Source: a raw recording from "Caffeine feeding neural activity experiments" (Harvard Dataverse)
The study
Five starved (this one 21-23 h), tethered female Drosophila were imaged in 4-min trials before, during and after drinking sucrose alone (one fly), or sucrose with 8 mg/ml (one) or 40 mg/ml caffeine (three). Pre-feeding trials and the sucrose-only fly are the controls; trials of one fly are repeated measures.

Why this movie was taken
It is one whole trial of high-caffeine fly 2, on an air-supported ball, starting 5.2 min after the start of its feeding trial (40 mg/ml caffeine + 8 mg/ml sucrose). Top left: two-photon cross-section of the cervical connective (axons between brain and nerve cord), dorsal up (inferred), 0.48 µm/px across; pan-neuronal GCaMP6f green (calcium), tdTomato magenta (anatomy); not motion-corrected. The record places the paired giant fibres at the dorsal midline. Top right: motion-corrected GCaMP dF/F, black 0 or less, blue 40%, red 100%, orange 200%, yellow 300%, white 400% or more; F0 is from this trial's own dim frames, and residual motion can mimic signal, mainly at edges. Bottom: synchronised side camera, head right, scale unknown. 243 frames, 0.986 s each, each averaging 16 scans; moving legs or ball blur and steps are not resolved. No feeding time falls within the movie.

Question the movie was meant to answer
How do calcium signals across the connective, and the fly's behaviour, vary over this post-feeding trial?

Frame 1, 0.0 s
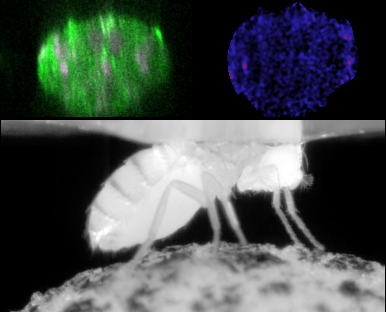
The cervical connective is the fly's main neural link between brain and nerve cord. Descending axons carry commands to the circuits that drive legs, wings and abdomen, while ascending axons report body state to the brain. The cross-section cuts many of these axons at once. GCaMP6f brightens as calcium enters active axons, mostly through voltage-gated channels during spiking, and tdTomato marks their anatomy whether or not they fire. The giant fibres, large descending axons for escape, are recorded as lying at the dorsal midline.

The experiment asks how activity and behaviour vary after a starved fly drinks concentrated caffeine. In other work, caffeine keeps flies awake through dopamine signalling, without needing their one known adenosine receptor (PMC4751479). It can also inhibit phosphodiesterases and open ryanodine receptors, releasing stored calcium, so a calcium rise here need not mean spiking alone.

At this moment the fly stands quietly: all visible legs are sharp and planted on the ball, and the proboscis is retracted. The connective sits slightly above its own F0, at roughly 15–20% dF/F through the interior, in a fine, noise-like speckle with no coordinated rise at the dorsal midline. A few lateral spots reach about 80%; these may be active axons, but those at the edge could be residual motion. Because F0 comes from this trial, this low reading cannot show whether caffeine has already shifted resting calcium.

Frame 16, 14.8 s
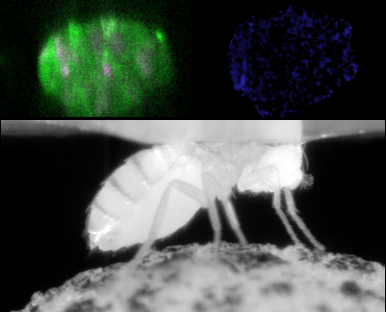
The fly keeps resting, and the connective drifts down to near its own F0 with no coordinated burst of axonal activity. The legs remain planted in the same stance, and there is no walking, grooming or proboscis extension.

The small lateral spots fade within about five seconds. One lies inside the edge and keeps its place at 0 and 2 s, so it may be a small group of axons whose firing slowed, letting pumps clear calcium. The wider signal does not fall steadily: it dips near 7.9 s, partly recovers, then reaches about 5% dF/F at 14.8 s.

That wider drift is probably not a change in firing. tdTomato, which does not sense calcium, dims and recovers at the same moments, and the axon texture smears at 14.8 s. Small movements of the connective in or out of the imaging plane, on top of some bleaching, would dim both labels together. The dorsal midline shows no distinct giant-fibre rise. A quiet stretch this short neither supports nor excludes a caffeine effect.

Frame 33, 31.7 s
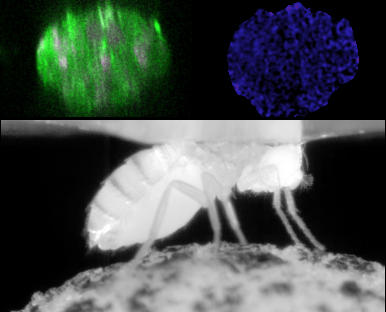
The connective shifts inside a resting fly: between about 25 and 31 s it moves dorsally by roughly 3–4 µm, while the stance stays planted with no stepping, grooming or proboscis extension. Neck muscles, gut or other internal organs could move it without moving the legs, though which one acted is not visible.

GCaMP6f wavers around its baseline over the same stretch. It rises weakly across most of the section at 17.8 s, sinks from 20.8 to 25.7 s, then climbs to about 15% dF/F by 31.7 s. tdTomato brightens and dims with it, so these swings mainly report how much of the tissue sits in the plane, and they give little reason to infer changing background firing or arousal.

One lateral flank stays slightly above the rest even in the troughs. dF/F shows change from this trial's own dim frames, so steady firing would be hidden in F0; the flank is only somewhat brighter now than at other times. The giant-fibre region shows no separate rise, and nothing here suggests a steady caffeine-driven calcium rise.

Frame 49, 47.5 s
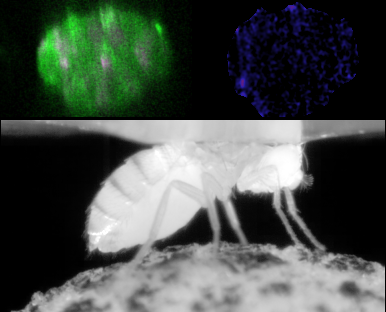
A small group of axons low on one flank probably becomes active just before the fly makes a tiny stance adjustment. Their GCaMP6f signal builds from about 35 s to roughly 80–100% dF/F at 38.6–39.6 s, and the opposite flank rises more weakly with it. At 40.6 s the ball slips very slightly tailward and the stance legs shift with it, without a resolved step; the rest of the time the legs stay planted and the proboscis stays in.

The flank signal nearly disappears at 42.6 s, then returns around 46.5 s. tdTomato does not brighten at that spot, and GCaMP6f rises about 2–3% relative to tdTomato through the interior at 38.6–39.6 s, so local calcium entry during firing is more likely than edge motion alone. The axons' identity and direction are unknown; they might carry postural drive or body feedback.

The diffuse signal falls close to zero at 47.5 s and tdTomato dims with it, so that dip is a change in the tissue sampled more than in firing. Weak spots at the dorsal edge do not establish giant-fibre activity.

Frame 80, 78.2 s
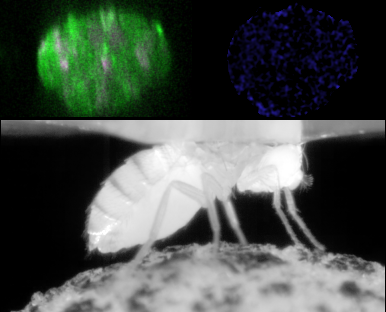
The flank axons quieten as the fly keeps resting, and by 78.2 s the connective is close to its baseline throughout. Their GCaMP6f signal is still about 50–70% dF/F from 52.5 to 55.4 s but has largely gone by 57.4 s, which fits slower firing followed by calcium clearance. Weak paired streaks near the flank at 63.3 and 73.2 s may be brief renewed activity in the same bundle, though their stripe-like shape also suggests imperfect motion correction. The spots on the ventral and lateral margins at 73.2 s are even less secure.

The diffuse signal slides from about 14% dF/F near 48 s to under 5% by 78.2 s. tdTomato slides down with it while the ratio of the two stays flat, so this is bleaching or a slow change of depth, not axons gradually falling silent. The same comparison means resting calcium relative to tdTomato is steady here.

The dorsal midline shows no sustained giant-fibre rise, the planted stance is unchanged and the proboscis stays retracted. About 6.5 min after the feeding trial began, no progressive calcium rise or caffeine-like restlessness is visible.

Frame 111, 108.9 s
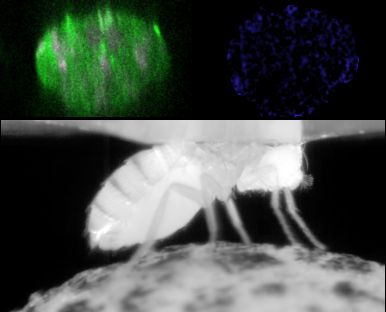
The fly starts a rhythmic bout of proboscis extensions with no feeding recorded here, its first large movement of this trial. The proboscis is out at 84.1 s and then appears about every two seconds: at least seven extensions by 99.0 s and a smaller one at 101.9 s, often fully retracted between. The feet stay planted throughout. Feeding drive, residual sugar taste or caffeine could drive them, but flies also extend the proboscis spontaneously at rest.

The connective shows no broad GCaMP6f rise during the bout. Its near-silence at 99.0 s comes with dim tdTomato, so it is partly optical, but GCaMP6f relative to tdTomato does not rise either. In other work, proboscis motor neurons lie in the brain's subesophageal zone (PMC5315463), so the movement needs few connective axons. Some ascending neurons do encode proboscis extensions, apparently counting them over tens of seconds (PMC10076225); so few axons could be lost in this average. Weak dorsal-midline streaks at 93.0 s coincide with smeared tissue, so they are poor evidence for giant-fibre firing.

At 108.9 s the ball rolls slightly tailward and some legs blur while the forefeet stay nearly in place, suggesting the start of a small stance adjustment.

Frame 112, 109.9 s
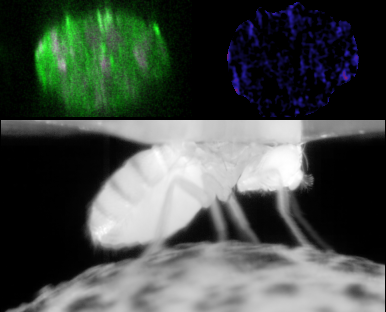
The fly breaks its long rest with a real leg movement. After the slight tailward roll a second ago, all the visible feet shift headward together and the ball's surface pattern moves the same way, so the stance legs are probably rolling the ball under the body, equivalent to a small backward shift. The ball turning by itself and dragging the feet could look similar. The leading foreleg is faint and smeared, so it moved during the average and may have lifted, but no step cycle is resolved, so backward walking is not established. The faint haze below the head could be leg or proboscis blur.

GCaMP6f rises modestly in the connective at the same time, mainly along both lateral flanks and in a dorsal-midline streak, with a few spots near 70% dF/F. tdTomato does not rise with it, so at least part of this is probably calcium in axons. Descending motor drive and ascending leg feedback would both fit, and this timing cannot separate them. One flank spot lies inside the margin and is the better candidate for axonal firing. The edge spots and the streak could be movement-related, so giant-fibre activity is not shown.

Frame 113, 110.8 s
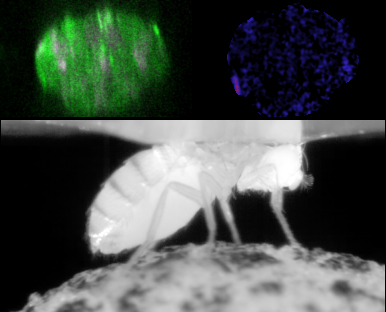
The fly pushes back the other way and settles in a new stance. The ball's surface pattern and the visible feet move tailward together, past where they stood before the movement, so the planted legs probably push the ball back and leave the body slightly forward, by about 4% of its visible length. A ball rocking passively would look similar. The leading foreleg has come down well tailward of its old place and now overlaps its partner, so that leg probably lifted and stepped. The legs and ball are now sharp, so the movement was largely over before most of this average. One replaced foot and a small net shift favour a stance adjustment over sustained walking.

The connective quietens at the dorsal midline and at the better-placed flank spot from the last frame, so those weak rises accompanied the movement but did not outlast it. On the opposite ventrolateral flank, a patch grows to about 70% dF/F. Axons carrying leg or abdominal feedback could be firing there, but the patch hugs the margin and has no clear matching brightening in raw GCaMP6f, so residual motion remains likely.

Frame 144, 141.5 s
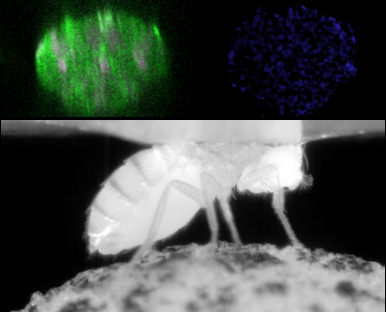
The fly returns to rest after its brief stance adjustment, and the connective falls back to baseline with it. The ventrolateral patch has gone by 115.8 s and does not return with comparable strength. Axons that fired around the movement and then fell silent would fit, because pumps can clear calcium within that gap, but so would residual motion ending as the body settled. Either reading ties the patch to the movement rather than to a lasting change in excitability.

GCaMP6f then stays very low, mostly under 6% dF/F, with weak speckle and no distinct dorsal-midline rise. The slightly stronger speckle by 141.5 s comes with slightly brighter tdTomato and an unchanged ratio between them, so a small shift of the tissue explains it better than more background firing.

The new stance holds with the two forelegs overlapping, while feet and ball creep very slightly headward as the legs relax. The proboscis stays retracted throughout. About 7.5 min after the feeding trial began, the single adjustment has not led to sustained restlessness.

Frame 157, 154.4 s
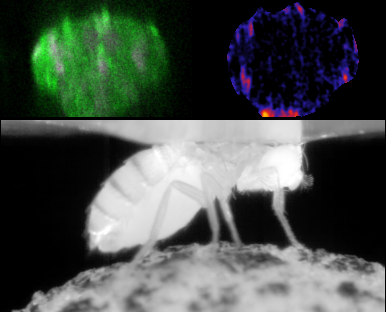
The fly stays at rest, apart from a slight bulge of the mouthparts at 148.5 s, until movement begins in the connective and the stance together. The connective shifts sideways by about 1.5 µm over 152.4–154.4 s, and at 154.4 s the ball also begins to roll slightly headward under planted legs. A postural push or internal contraction could do both; neither clearly leads within these one-second averages.

GCaMP6f appears faintly on the ventral side and flanks at 152.4 s, and by 154.4 s it rings the margin. The strongest patch, about 200–250% dF/F, lies on the ventral edge where the field cuts the tissue off. tdTomato brightens there too, so this patch is tissue moving into view, not firing.

Some calcium rise is more credible. Ventrolateral patches of roughly 80% lie inside the margin on both flanks, and in the interior GCaMP6f rises about 3% relative to tdTomato, beyond its resting scatter. Axons carrying descending drive or body and neck feedback could be firing as the stance shifts, although a change of depth could also alter that ratio. The dorsal edge spot does not establish giant-fibre activity.

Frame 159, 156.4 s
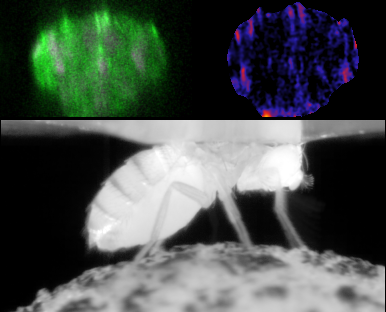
The fly breaks its rest by repositioning its legs, building on the slight ball movement of the last two seconds. The stance holds at 155.4 s apart from a slight bend in one middle-region leg; by 156.4 s that leg has left its planted place, leaving only a faint trace, and probably overlaps its neighbour farther headward. A faint fan ahead of the foreleg suggests rapid leg movement, perhaps a swing. The ball's surface shifts only modestly, so a step or brief grooming fits, but sustained walking is not established.

GCaMP6f rises with the movement: weak streaks spread through the interior and along the midline, and the ventrolateral signals persist on both flanks. Interior GCaMP6f is now about 5% above its resting relation to tdTomato, so this is probably more than tissue entering the plane. In other recordings from this connective, most descending neurons are tied to walking and a smaller group to head grooming (PMC9605690), and leg feedback could add to them. Paired dorsal-midline streaks approach 100% dF/F where the giant fibres are recorded, but the tissue has also sharpened there, so firing is unproven and nothing resembles an escape.

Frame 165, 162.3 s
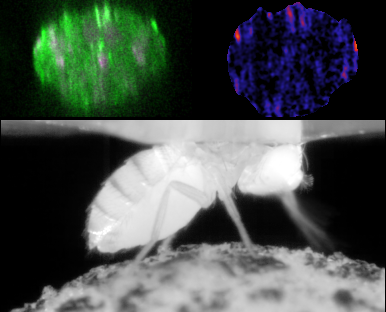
The fly is probably grooming with its forelegs, rubbing them together or against the head, while the visible middle and hind legs stay planted. A fan of foreleg blur recurs ahead of the head, and at 160.3 and 162.3 s the previously sharper foreleg also swings forward and smears. The ball shifts little, so this repetition favours grooming over a single step, though individual strokes are unresolved.

The ventral GCaMP6f patch stays strong to 159.3 s, vanishes at 160.3 s, returns at 161.3 s and vanishes again as the connective moves dorsally and brings its ventral margin into view. tdTomato brightens there too, so the patch reports displacement. The ventrolateral spots peak near 157.4 s and weaken as posture changes, so they may combine firing and displacement.

A dorsolateral spot on one flank behaves differently: it holds near 100% dF/F in both postures for as long as the forelegs stroke. GCaMP6f also stays raised relative to tdTomato in the interior. A few axons engaged in foreleg movement or touch feedback would fit, although both postures share a sideways shift. Paired dorsal-midline streaks persist too, but no escape occurs. A caffeine effect cannot be separated from ordinary grooming.

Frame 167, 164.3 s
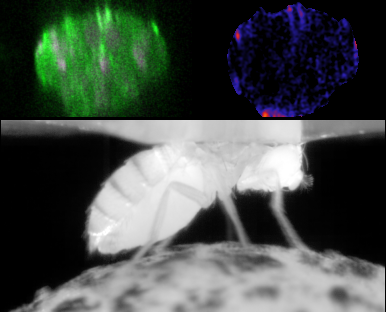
The fly ends its grooming-like bout by bringing its forelegs down, then begins another stance adjustment. At 163.3 s one foreleg is back near the ball while a fan of blur ahead of it shows strokes continuing; by 164.3 s the fan is gone. A faint middle-region leg appears behind the sharper one, so a leg moved during that average. The middle foot and ball shift slightly tailward, as if the legs pushed the body a little forward, but sustained walking is not established.

GCaMP6f falls toward baseline through most of the connective as the strokes stop, but tdTomato dims with it, so much of the fall is optical. Interior GCaMP6f stays about 3% above its resting relation to tdTomato, which suggests that some axons remain active, or still hold calcium, after the strokes. The connective also drops ventrally, returning its ventral margin to the field edge, where the strong patch reappears; this again supports displacement over firing. The dorsal-midline streaks weaken in dF/F yet stay bright in raw GCaMP6f, so their raw brightness is weak evidence of giant-fibre activity.

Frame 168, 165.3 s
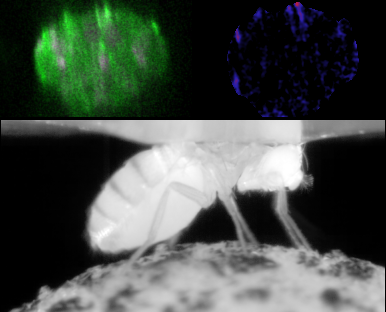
The fly completes what looks like a forward step or a stance correction after grooming. The faint middle-region leg seen behind its neighbour has gone, and a clear leg now stands ahead of it, so that leg probably swung headward and landed. The hind foot, the other middle foot and the ball's surface shift tailward together, by about 4% of the visible body length, consistent with planted legs pushing the body forward. Two foreleg shafts now lie side by side, with a faint blur ahead of them, so a foreleg probably moved too. One such exchange does not establish walking, and leg identities are uncertain.

The connective's dF/F sinks toward baseline during this movement, but tdTomato drops sharply in the same frame. Relative to tdTomato, interior GCaMP6f is still about 4% above rest, so the axons probably have not fallen silent; the plane has changed and dimmed both labels. The ventral edge patch vanishes as the connective shifts slightly dorsally, again favouring displacement. Weak dorsal-midline streaks persist, strongest at the very edge, so giant-fibre firing remains unproven.

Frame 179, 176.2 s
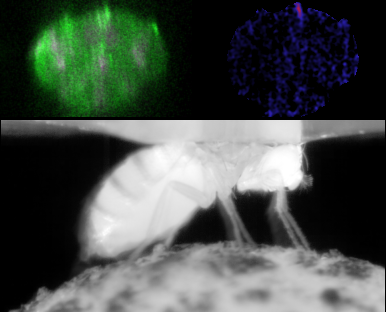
The fly rests for about ten seconds after its stance correction, with two slight protrusions of the proboscis at 168.2 and 171.2 s, then moves its abdomen and legs together. The feet stay planted through 174.2 s, but by 176.2 s the abdomen smears tailward and downward toward the ball, and faint ghosts trail the middle and forelegs. Sharp legs remain near their old places and the ball's pattern is little changed, so this was probably a brief stretch or push within the average rather than a net step.

During the rest, GCaMP6f relative to tdTomato falls from about 4% above its resting level at 166.3 s to under 1% by 173.2 s, which fits axons quietening and pumps clearing calcium. A weak diffuse dF/F rise at 167.3 s comes with brighter tdTomato, so it is mainly optical. The weak rise at 176.2 s accompanies the movement, and commands or feedback could contribute, but it is small and the tissue has also shifted sideways. The dorsal-midline streak waxes and wanes through rest, reaching about 90% dF/F, so it does not simply follow leg movement. In other work some descending axons close to the giant fibres are active at rest (PMC9605690), so giant-fibre firing remains unproven.

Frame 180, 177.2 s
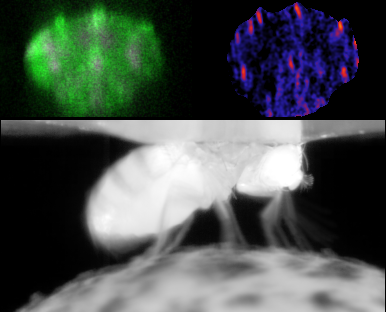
The fly breaks into a vigorous whole-body movement, the strongest so far. All the visible legs smear, and the ball's surface blurs along its direction of rotation even more than in the earlier stance adjustment, so the legs are driving the ball rather than stretching in place. A few fast steps, a push or a struggle would all fit; steps and direction are unresolved, and a fan of foreleg blur ahead of the head could be swings or grooming-like strokes. The abdomen, pushed down a second ago, has lifted and drawn up, leaving a faint trace below.

GCaMP6f rises across the connective with this movement, to about 20% dF/F through the interior with discrete spots near or above 100%. Two sit at roughly matching places on opposite flanks, with others along the midline and ventrally. Interior GCaMP6f is about 8% above its resting relation to tdTomato, the clearest calcium rise so far, and paired tracts carrying descending leg commands or ascending feedback would fit. The connective also jumps sideways by about 2.5 µm and tdTomato shows streaks where correction fails, so individual spots are less secure than the overall rise. Giant-fibre firing is still unproven.

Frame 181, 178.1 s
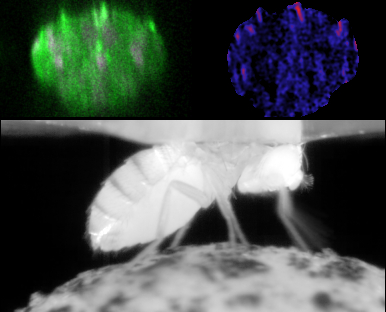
The fly's vigorous movement stops within about a second, leaving one foreleg active. The hind and middle legs are planted and fairly sharp again, and the ball's pattern is readable, displaced tailward by only about 4% of the visible body length, so any walking was at most a very short burst. One foreleg stands on the ball while the other probably makes the fan of blur ahead of it, as in grooming-like strokes or searching. The abdomen has lowered and lengthened, its segments now distinct and its tip near the ball; abdominal muscles may be holding this posture, but its purpose is unclear.

GCaMP6f falls across the connective as the movement ends, but not at once: relative to tdTomato the interior is still about 4–5% above rest. The paired flank spots fade, one almost completely, and the discrete midline spots disappear, which fits reduced leg commands or feedback followed by calcium clearance. The connective has also shifted sideways and its texture has sharpened, so a plane change may contribute. The dorsal-midline streak persists at the edge, again outlasting whole-body movement without establishing giant-fibre firing.

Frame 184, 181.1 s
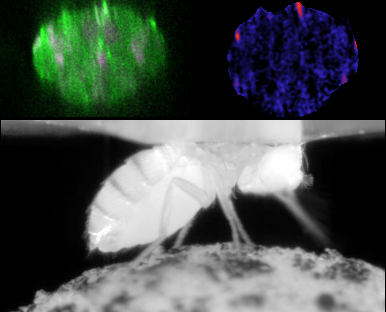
The fly shifts from partial to full foreleg use, probably front-leg rubbing or head grooming. One foreleg stood on the ball with blur ahead of it until 179.1 s. By 180.1 s it too has swung forward, and at 181.1 s the forelegs form a smeared shaft reaching ahead of the head with a faint fan above. The middle and hind legs stay planted and the ball barely turns, which favours grooming over walking. The abdomen stays lowered.

The connective does not brighten broadly; relative to tdTomato, interior GCaMP6f keeps settling after the whole-body movement, to about 2% above rest. A few small signals appear or grow: a dorsolateral spot just above 100% dF/F, a ventrolateral one on the opposite flank, and the dorsal-midline edge streak. The dorsolateral spot sits where one glowed during the earlier foreleg bout, when it held its brightness whether the connective lay ventrally or dorsally. Foreleg commands or touch feedback in a few axons would therefore fit it better than the dorsal shift alone, which was mostly complete by 179.1 s. It still hugs the margin, so residual motion is not excluded. Giant-fibre firing remains unproven.

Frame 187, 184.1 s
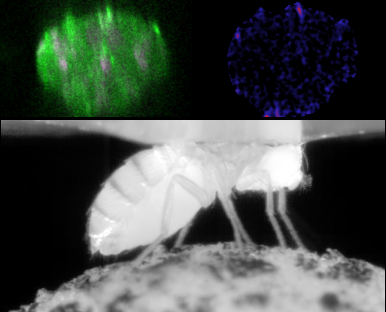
The fly ends its foreleg grooming-like bout and returns to a six-legged stance. Both forelegs still smear into a fan ahead of the head at 182.1 s. At 183.1 s faint leg traces nearer the body join the fan, so the forelegs were probably being lowered during that average. By 184.1 s both stand sharp on the ball. The middle and hind legs stay planted and the abdomen stays lowered, so this is not walking, although the ball's near surface begins to drift headward.

As the strokes stop, GCaMP6f falls toward baseline across most of the section. tdTomato dims as well while the connective drops ventrally by about 2 µm, so much of the diffuse fall is optical; the remaining calcium excess of about 2% over tdTomato is gone by 184.1 s. The dorsolateral spot stays near 90% dF/F through 183.1 s, although the connective has already begun dropping, then fades with the forelegs down. That keeps foreleg-related firing credible, but the drop in the final frame could also contribute. The ventral edge patch reappears with this drop, again favouring displacement. The dorsal-midline streak weakens but persists, without establishing giant-fibre firing.

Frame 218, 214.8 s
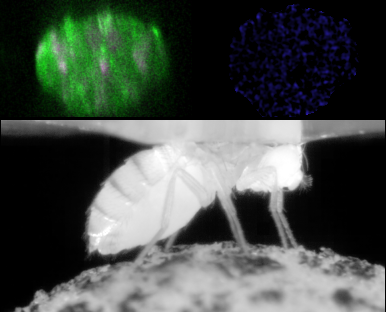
The fly settles back into rest for about 30 s but keeps working its proboscis. Slight protrusions recur between about 186 and 190 s, followed by clear extensions at 192.0 and 196.9 s, each retracted by the next second. No broad GCaMP6f rise comes with them, and GCaMP6f relative to tdTomato stays at its resting level. The feet stay on the ball, but those on the far side creep tailward while the ball's near surface drifts headward, quickly at first and then more slowly. This suggests a small turn of the ball as the stance relaxes, or passive drift, without resolved steps. The abdomen stays lowered, so holding this posture does not require a visible sustained calcium rise here.

The flank and ventral edge signals fade by 189.0 s, and a ventrolateral patch at 194.0 s is brief. Diffuse signal almost vanishes at 199.9 s, then rises modestly at 204.9 and 209.8 s; tdTomato dims and brightens with it, so this is mainly the tissue sampled, not firing. The dorsal-midline streak reaches roughly 70–85% dF/F at 204.9 s but is gone at 209.8 s, although raw paired streaks remain bright, so misalignment remains as plausible as giant-fibre firing. Nearly 9 min after the feeding trial began, no sustained calcium rise or restlessness is visible.

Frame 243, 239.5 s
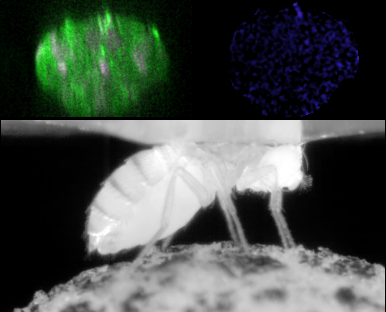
The fly stays at rest to the end of the trial, except that its proboscis extends clearly twice, at 217.7 and 224.7 s, with no feeding recorded. Each extension is over by the next second and brings no broad calcium rise, like the earlier ones, so the behaviour recurs singly here rather than in a rhythmic bout.

The connective shows only weak, diffuse fluctuations. GCaMP6f sinks at 218.7 s, rises modestly at 227.6 s, falls at 231.6 s and recovers by 239.5 s. tdTomato follows the same course and both rises come with sharper axon texture, so small shifts of the tissue explain them better than background firing or arousal. The dorsal-midline streak, faint at 235.5 s, is clearer at 239.5 s as the raw paired streaks sharpen, and still does not establish giant-fibre firing.

The far-side feet keep creeping tailward, most visibly a middle foot separating from its partner, while the near ball surface edges headward. This continues the slow ball turn, without resolved steps. The abdomen stays lowered.

About 9.2 min after the feeding trial began, the trial ends in quiet. Its larger signals clustered around brief movements, partly through tissue displacement, with no sustained calcium rise or restlessness. A caffeine effect needs comparison with the pre-feeding and sucrose-only trials.

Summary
The cervical connective carries commands from brain to nerve cord and body feedback back to the brain; GCaMP6f reports calcium in these axons. The fly mostly rests until about 152 s. A small flank signal builds to 39.6 s, just before a tiny stance slip at 40.6 s. A rhythmic bout of at least seven proboscis extensions, about two seconds apart, runs from 84.1 to 99.0 s, and the fly adjusts its stance at 108.9–110.8 s. The connective and ball begin to shift together by 154.4 s, and a leg is repositioned at 156.4 s. Probable foreleg grooming follows to about 163 s, then a stance correction by 165.3 s. After ten quiet seconds the abdomen and legs move at 176.2 s, and the whole body at 177.2 s, with the trial's largest interior calcium rise. A second foreleg bout ends by 184.1 s. The fly then rests, abdomen lowered, extending its proboscis at 192.0, 196.9, 217.7 and 224.7 s, while feet and ball drift slowly.

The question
Partly answered. Slow and flickering changes in the diffuse signal during rest follow tdTomato closely, so they mainly report tissue position and bleaching, not firing. GCaMP6f rises beyond tdTomato around movements: about 3% at 109.9 s, 3–6% from 154.4 to 167.3 s, including the stance correction at 165.3 s, and 8% at 177.2 s, settling within several seconds. Proboscis extensions bring no broad rise. Tissue displacement explains the ventral edge patch, and giant-fibre activity is unproven. I saw no sustained calcium rise or restlessness 5.2–9.2 min after the feeding trial began. The sucrose-only fly, in the same window, moved for most of its trial with larger calcium pulses and also extended its proboscis while standing, so nothing here is specific to caffeine. Because F0 is trial-specific, a steady shift would be hidden, and one fly per condition cannot separate caffeine from individual differences.

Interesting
1. Ventrolateral spots light up at roughly matching places on both flanks at 154.4–159.3 and 177.2 s, and similar flank spots appear when the sucrose-only fly moves. They could be paired tracts carrying leg commands or feedback. Confidence is moderate, because depth shifts also occur. Volumetric imaging with tdTomato ratioing, then cell-type-specific GCaMP with faster leg tracking, would test this.

2. A dorsolateral spot glows near 100% dF/F during both foreleg bouts (156.4–164.3 and 181.1–183.1 s), whether the connective lies ventrally or dorsally, and fades as the forelegs come down. It may be a few axons engaged in foreleg grooming; other work finds descending neurons tied to head grooming (PMC9605690). Confidence is low to moderate, because it hugs the margin and both bouts share a sideways shift. Many more bouts, with depth tracked, would test it.

3. The proboscis extends during rest without recorded feeding, rhythmically at 84.1–99.0 s and singly later, with no broad connective surge. The sucrose-only fly does so too, so caffeine is not needed, though it may change the rate. Local head circuits may suffice, yet some ascending neurons are reported to track extensions (PMC10076225). High-speed video across pre-feeding, sucrose-only and caffeine trials, with imaging of those neurons, would test this.

